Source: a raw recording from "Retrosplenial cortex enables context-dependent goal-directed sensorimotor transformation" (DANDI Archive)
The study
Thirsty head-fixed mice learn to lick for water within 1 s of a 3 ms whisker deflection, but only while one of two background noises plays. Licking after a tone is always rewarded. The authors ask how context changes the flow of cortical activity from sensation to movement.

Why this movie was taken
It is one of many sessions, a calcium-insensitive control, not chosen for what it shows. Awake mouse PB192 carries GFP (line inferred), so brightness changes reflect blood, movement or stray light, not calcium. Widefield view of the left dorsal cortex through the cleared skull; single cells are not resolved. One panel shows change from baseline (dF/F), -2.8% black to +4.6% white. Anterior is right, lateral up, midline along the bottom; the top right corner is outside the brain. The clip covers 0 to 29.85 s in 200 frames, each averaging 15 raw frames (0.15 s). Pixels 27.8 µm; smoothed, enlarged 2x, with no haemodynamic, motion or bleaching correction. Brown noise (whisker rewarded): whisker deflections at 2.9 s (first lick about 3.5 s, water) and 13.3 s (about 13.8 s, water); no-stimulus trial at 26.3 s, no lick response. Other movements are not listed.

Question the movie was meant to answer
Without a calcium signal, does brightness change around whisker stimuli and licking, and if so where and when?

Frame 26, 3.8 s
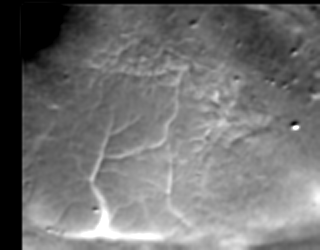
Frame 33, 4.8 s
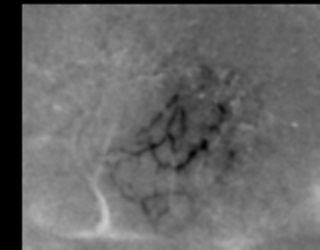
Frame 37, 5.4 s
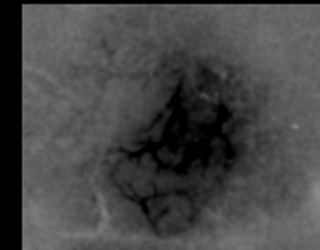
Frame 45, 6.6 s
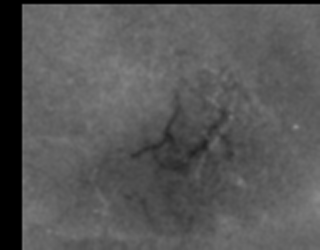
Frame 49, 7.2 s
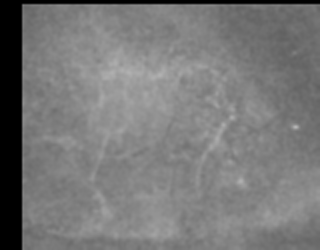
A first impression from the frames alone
The main arterial surge and its clearing seem tied to when movement stops, not only to deflection or movement onset. In all three filling cycles the arteries darken only weakly while the brain is displaced. The deep surge comes about half a second after the paired edges fade. Edges are gone by 4.8 s, before the 15.3 s frame, and mostly by 21.9 s; surges follow at 5.1-5.4, 15.6-15.8 and 22.4-22.5 s. Clearing starts near 6.0, 16.5 and 22.9 s, roughly 1.2-1.3 s after each movement ends. The shortest movement also gives the shortest, shallowest cycle. The notes timed events from deflection or movement onset only. Inference: the blood response may integrate movement with a lag of about a second, or release of pressure on the brain as the body relaxes may let dilating arteries fill abruptly. Movement ends are known only to a few frames and there are only three events.

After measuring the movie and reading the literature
Brain arteries start filling before movement stops
In seven of seven longer movements by two head-fixed mice, arteries over the middle of the cortex had begun to darken before the first bout of movement ended, and they were darkest about two seconds after it began, so stopping is not what starts the filling, although a pause in movement may still sharpen the last step.

What cannot be tested comes first: no body video, pressure, vessel diameter or full-rate registration was available, so cause is inferred throughout.

The first reader saw the central arteries turn deeply dark just after the brain stops shifting, and proposed that movement end, or a pressure release then, sets the timing. The order is real in 3 of 3 cycles: artery contrast peaks 0.30-0.60 s, and tissue is darkest 0.90-1.05 s, after displacement ends. But 'only weakly dark while displaced' fits the third cycle alone. With surrounding tissue subtracted, the filling is a ramp already 94, 66 and 36% complete at bout end. It looked late because vein and tissue brighten during movement and because the centre clips at black.

Three bouts of similar length cannot separate onset from offset, so I scored four more in two other GFP movies. In 7 of 7 bouts, in two mice, a quarter of the filling precedes the first-bout end; in 5 of 7, half does. Peaks come 1.95-2.55 s after onset. In 2 of 2 bouts of the same mouse's other session the peak precedes the final end of displacement. Graded displacement predicts artery contrast across movies at r = 0.77-0.86 and beats bout ends in 4 of 4 pairings.

Evidence against is real. Every peak follows the first-bout end. In that other session one surge resumed after a plateau, 0.45 s after a bout ended, and the other steepened after a lull. Bout ends beat bout onsets in 1 of 4 pairings, and onsets beat graded displacement in 1 of 4. Two PB200 bouts of different length gave equal amplitude. So accumulation over movement is not separated from a fixed onset response, and a sharpening effect of pauses is not excluded.

Could processing produce it? Averaging 15 raw frames blurs timing by up to 0.15 s; subtracting a fixed percentile per pixel cannot move events; clipping truncates peaks and exaggerates abruptness. Clip edges cut bouts short, and the PB200 artery mask came from the filled frames it measures. None of these would make a branched vessel tree darken before movement ends.

I conclude (about 75%) ordinary movement-evoked arterial dilation, preceded by blood leaving large veins. PMC11931294 already reports that sequence for running, PMC12119086 the GFP artefact, and PMC7556878 larger responses in longer locomotion. The source passages I read discuss none of this timing. Lagged accumulation is partly supported; an offset trigger alone is not.

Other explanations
1. Movement end or a lull adds or triggers the surge, perhaps by release of pressure (about 0.15 as a real contributor; under 0.05 as the sole trigger). For: in 5 of 5 long bouts of mouse PB192 the deepest darkening follows an end or lull of displacement. Against: filling has begun before the end in 7 of 7; in mouse PB200 the steepest fall precedes the end by 1.05 and 0.60 s (2 of 2); in rec_16214186 artery darkening leads vein collapse in 2 of 2. Pressure untested.

2. Fixed onset response with no duration dependence (about 0.3, a variant of the best explanation). For: onset lags tight; onsets predict at 0.61-0.91. Against: brief bouts of 0.15-0.75 s in rec_16214186 give shallower, earlier dips (about -0.4 to -0.5 at 1.35-1.95 s after onset), though some run together.

3. Vein and tissue brightening masks a steady dilation; a complement that explains the apparent abruptness (about 0.7). Part of that brightening could be focus or stray light.

4. Clipping exaggerates the abruptness (about 0.3, contributor). The weakly clipped third event and unclipped tissue show the same sequence.

5. Pure image shift (under 0.03): darkening follows a branched tree in frames without paired edges, in both mice.

6. Response to whisker, tone or water (under 0.05): 1 of 3 cycles in the main movie (20.55 s) has no listed event.

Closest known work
NEAREST: PMC11931294 (passages opened). In awake mice the draining vein by the sagittal sinus loses haemoglobin within about 1 s of locomotion onset, before artery haemoglobin rises from about 2 s; the artery rise scales with event size, the vein decrease does not. Same: vein bright (less blood) first, arteries dark later. Differs: running, reflectance spectroscopy, older wild-type and disease-model mice; passages read align to onset, no offset analysis seen. What is left as new here: only that short task movements in GFP mice show the same order, and that final movement end is not needed (2 bouts of one mouse).

PMC12119086 (passages opened): GFP brightness changes at locomotion onset in two-photon and widefield imaging, attributed to blood, with brain motion following different kinematics. Differs: running, V1 and ACC averages, no artery-resolved timing.

PMC7556878 (passages opened): locomotion drives arterial dilation; blood volume change is larger in longer events. Differs: bouts over 5 s.

PMC9010417 (passages opened): amount and timing of locomotion alter evoked haemodynamics.

PMC4181491 (abstract opening only): most dural vessels constrict during locomotion. PMC7713412 (abstract opening only): rat running is followed by blood-flow surges 0.8-1.6 s after peak speed.

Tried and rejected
A check was an empty placeholder. Treating every brief shift as an onset or offset impulse predicted artery contrast at r -0.28 to 0.15 only. A generic first component for motion worked poorly outside the main movie, so a speck window was used. Automatic minima after brief bouts in the main movie were often captured by the next long bout and ignored. The shift null was run for 3 of 4 pairings, and only for graded displacement. Three literature searches on brain motion and intracranial pressure found nothing on movement offset. My first draft said that rec_16214186 shows movement end is not needed at all; on rechecking a check, a pause or lull preceded both surges there, so the claim is narrowed to the final end.

